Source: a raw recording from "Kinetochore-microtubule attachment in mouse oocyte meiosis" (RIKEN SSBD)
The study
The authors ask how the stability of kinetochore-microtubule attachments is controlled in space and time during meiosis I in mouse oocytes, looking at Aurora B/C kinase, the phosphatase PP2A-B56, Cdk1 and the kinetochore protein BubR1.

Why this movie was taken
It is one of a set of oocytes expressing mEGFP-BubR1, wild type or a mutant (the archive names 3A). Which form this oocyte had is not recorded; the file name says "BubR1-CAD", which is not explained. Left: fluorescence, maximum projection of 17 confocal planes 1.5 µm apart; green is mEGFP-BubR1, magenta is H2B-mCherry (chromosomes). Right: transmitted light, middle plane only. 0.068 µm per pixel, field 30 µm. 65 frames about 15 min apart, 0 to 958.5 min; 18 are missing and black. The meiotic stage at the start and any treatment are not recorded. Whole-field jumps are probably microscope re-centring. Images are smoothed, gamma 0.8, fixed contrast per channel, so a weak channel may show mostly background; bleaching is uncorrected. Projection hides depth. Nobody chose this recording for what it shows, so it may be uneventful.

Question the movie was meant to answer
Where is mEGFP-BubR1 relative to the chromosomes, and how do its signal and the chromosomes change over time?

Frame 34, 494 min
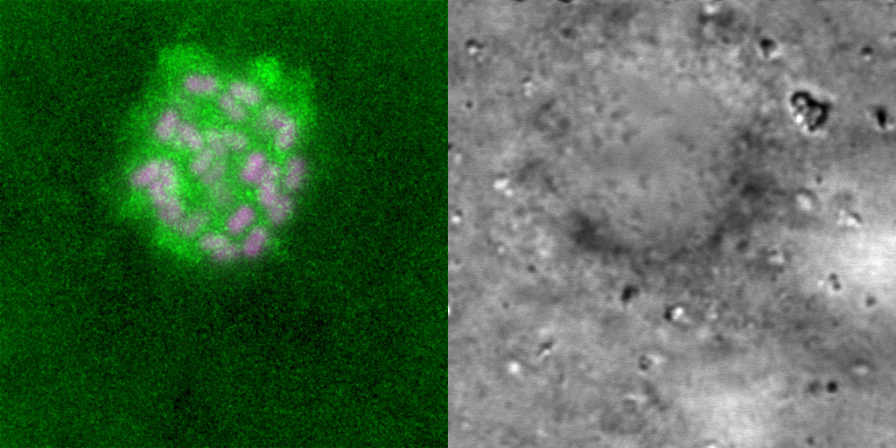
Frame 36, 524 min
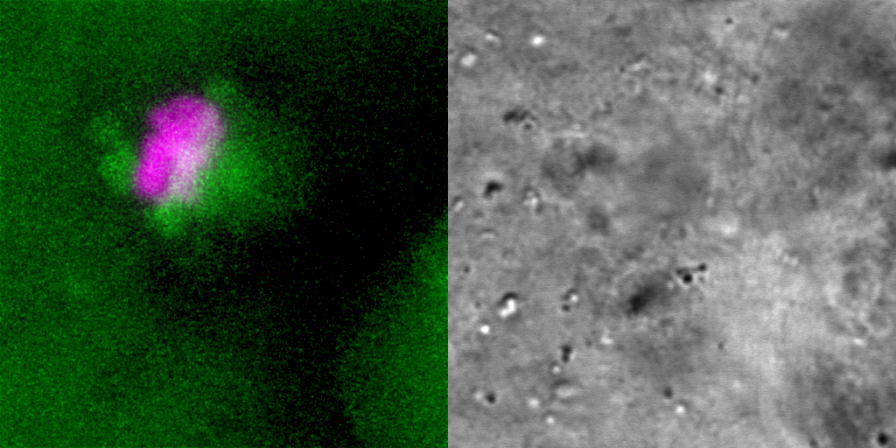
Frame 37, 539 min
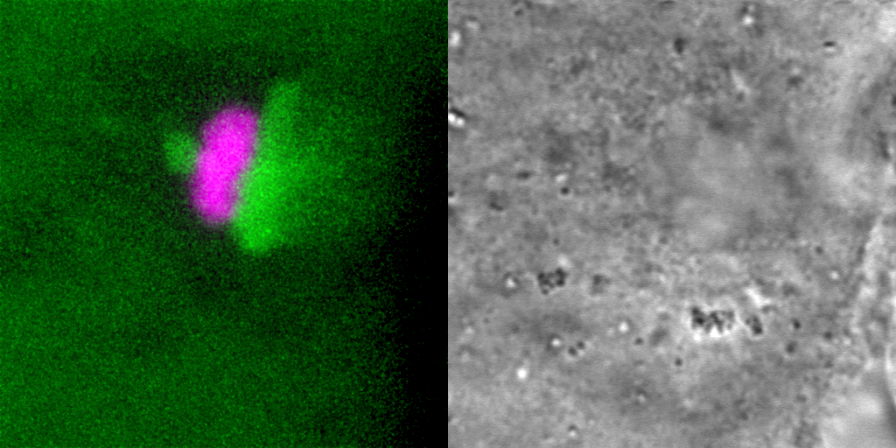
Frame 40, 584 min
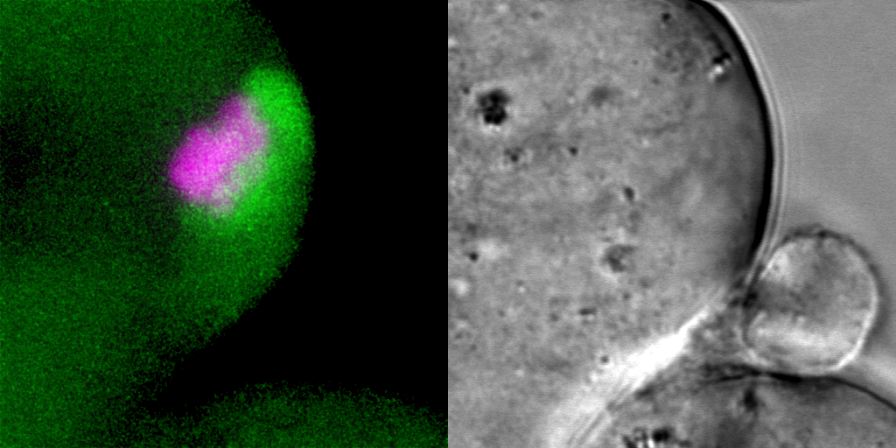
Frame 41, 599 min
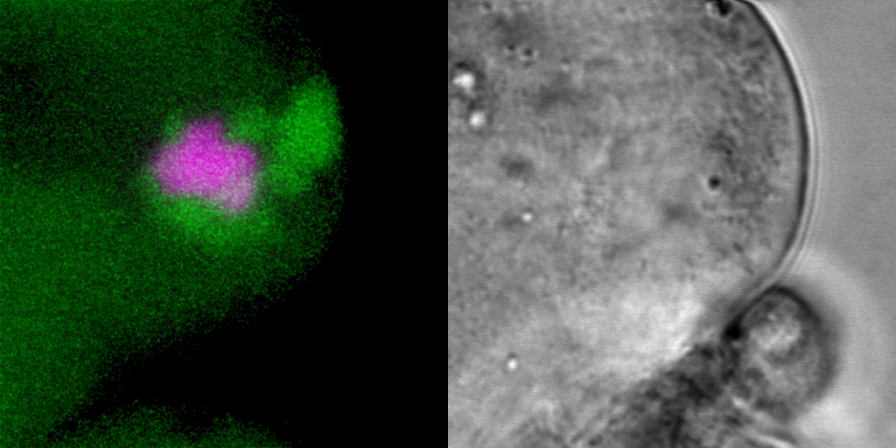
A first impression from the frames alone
BubR1 zone behaves like a shape-changing, chromosome-independent compartment that becomes lobed only after the homologues separate. Frames: the zone is smooth and rounded up to about 315 min. From 494 min it is brighter and lobed, and later it sends out blunt fingers, merges, rounds up, detaches balls and breaks up within 15-30 min steps. The fingers pass through gaps between chromosome clumps and reach beyond them without chromatin. Established: mammalian oocyte spindles have been described as containing a liquid-like domain rich in TACC3, with dynamic protrusions beyond the spindle. Inference: mEGFP-BubR1 may partition into such a domain, whose shape could change after anaphase I. This would explain the spindle-region signal without kinetochores better than simple microtubule binding. Organelle-poor or ER-rich cytoplasm remains a rival explanation, and rising expression could add to the brightness.

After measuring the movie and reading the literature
Glowing protein forms shifting blobs around the chromosomes
In this mouse egg cell and in one of three others, a tagged chromosome-attachment protein gathers around the chromosomes in a patch with blunt fingers and separate balls, and such balls are already present before the nucleus opens, so the separation of the chromosomes is not needed to make them.

What caused the pattern cannot be tested here: there is no second marker, inert protein, FRAP or dose series, frames are 15 min apart, and the oocyte's BubR1 form is unknown.

What is seen is firmer. In oocyte L16 the mEGFP-BubR1 zone becomes irregular after anaphase I. Solidity falls from 0.92-0.94 to about 0.8 and then 0.7 at all three thresholds, whereas a smooth disk with the same noise scores 0.99. Fingers extend about 3 µm beyond the chromatin hull, and separate balls appear. A maximum projection cannot create such fingers from a smooth convex body, but it can merge or separate bodies at different depths, so fusion and fission are not shown.

The claim that lobing begins only after the homologues separate does not hold. L16 has about 9-17 green balls in its cytoplasm at the first two frames, before nuclear envelope breakdown. They dwindle as the old nuclear volume fills with green. Its MI zone already carries small fingers and a satellite, although lobing at 494 min depends on the threshold. L23 has balls before breakdown, and fingers and balls around its metaphase I spindle and later. The early roundness of L16 is probably partly an end-on view (inference). The late brightening is matched by cytoplasm, and the measured enrichment falls.

The count is 2 of 4 oocytes. L21 and L6 look mostly diffuse by eye; their solidity was not usable. Their lack of early balls is real within the field, as injected balls at half their later zone level were recovered 10 of 10. L16 also has few kinetochore dots, 2-14 against about 32-40 in L21 and L6 to mid MI, and bright injected spots were recovered there. Excess protein entering a droplet-like phase would fit, but L23 has balls together with 25-34 clear early dots, and expression cannot be compared between movies.

A liquid-like spindle domain marked by TACC3 is established in mammalian oocytes. The nearest paper opened describes it and TACC3 condensates in oocyte cytoplasm; no passage read names BubR1. Left as possibly new is BubR1 in balls before breakdown and in fingers and balls by the spindle, in 2 of 4 oocytes. Passive concentration, which holds even for inert GFP in worms, may explain the smooth MI zone, where transmitted-light texture is low, but explains the cytoplasmic balls poorly. Overexpression aggregation remains open. The source paper could not be read; its abstract mentions only kinetochores.

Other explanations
1. Passive concentration in organelle-poor, ER-bounded space. For: transmitted-light texture in the zone is 0.57-0.80 of its surroundings in MI; inert tetrameric GFP does this in C. elegans. Against: L23 in MII has a ratio of 0.89-1.07 while lobes persist (single plane); balls occur outside the nucleus. L16 late is 0.66-0.92, which does not exclude it. About 0.2 for late lobes; likely contributes to the smooth MI zone.
2. Microtubule bundles or asters. For: streaks in the L23 spindle, disorganised late chromosomes in L16. Against: blunt ends, detached balls, balls before spindle assembly. About 0.15 as main cause.
3. Overexpression aggregates without physiological counterpart. For: 2 of 4 oocytes; a later paper by the same laboratory lists 30 pg of mEGFP-BUBR1 against about 1 pg for most constructs. Against: the material spreads through the spindle and changes shape. About 0.35, overlapping with the best explanation.
4. Vesicles or autofluorescence for the first balls. No matching body in one transmitted-light plane; about 0.1.
5. Projection: a maximum projection cannot make fingers from a smooth convex body, because a convex body projects to a convex outline, but it can hide lobes, merge bodies at different depths and make 'detached' or 'merged' only apparent. Viewing angle can explain the early roundness. Fusion and fission are thus not shown.

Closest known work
Nearest opened: PMC10899211. Same: describes the membrane-less liquid-like domain around oocyte spindles, holding 19 microtubule regulators, and large TACC3 condensates in oocyte cytoplasm around sperm centrioles and chromatin. Differs: TACC3 in fixed cells; BubR1 not named in passages read. What is left as possibly new: live mEGFP-BubR1 in balls before breakdown and in fingers and balls near the spindle, in 2 of 4 oocytes.
PMC6629549 (So et al. 2019, the original description): tried, not in the open collection; its protrusions are recalled, not read. PMC8102010 and PMC11461192: opened; TACC3 marks the domain and it needs Aurora A; no BubR1 in passages read. PMC12214816: opened; same laboratory and mEGFP-BUBR1-WT/3A constructs; passages read concern kinetochores. PMC7072534: opened; review stating that BubR1 unable to localise to kinetochores still works in oocyte MI; no zone described. PMC11222656: opened; inert proteins concentrate in worm spindle volume; no balls or fingers in passages read. PMC8660824 (NuMA phase separation): abstract only.

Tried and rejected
Anaphase as trigger: rejected. Rising enrichment: no support, the ratio falls. Noise or clipping as cause of lobes: rejected. Missed balls in L21/L6: rejected within the field by injection. Missed kinetochore dots in L16: rejected for bright spots; dots at 0.15-0.25 would be missed in all movies. Solidity as a control in L21/L6: failed, 0.63-0.90 depending on threshold; early L23 solidity also depends on threshold (0.89/0.79/0.74), so its MI lobing rests on frames 24-30 (0.82/0.82/0.78) and on the images. Detached-blob counter in later MI: unreliable, 0 in most L16 frames and up to 9 in dim L21 frames. L6 frame overlap of 0.18: segmentation failure, not used. Organelle exclusion: suggestive in MI, inconclusive later.

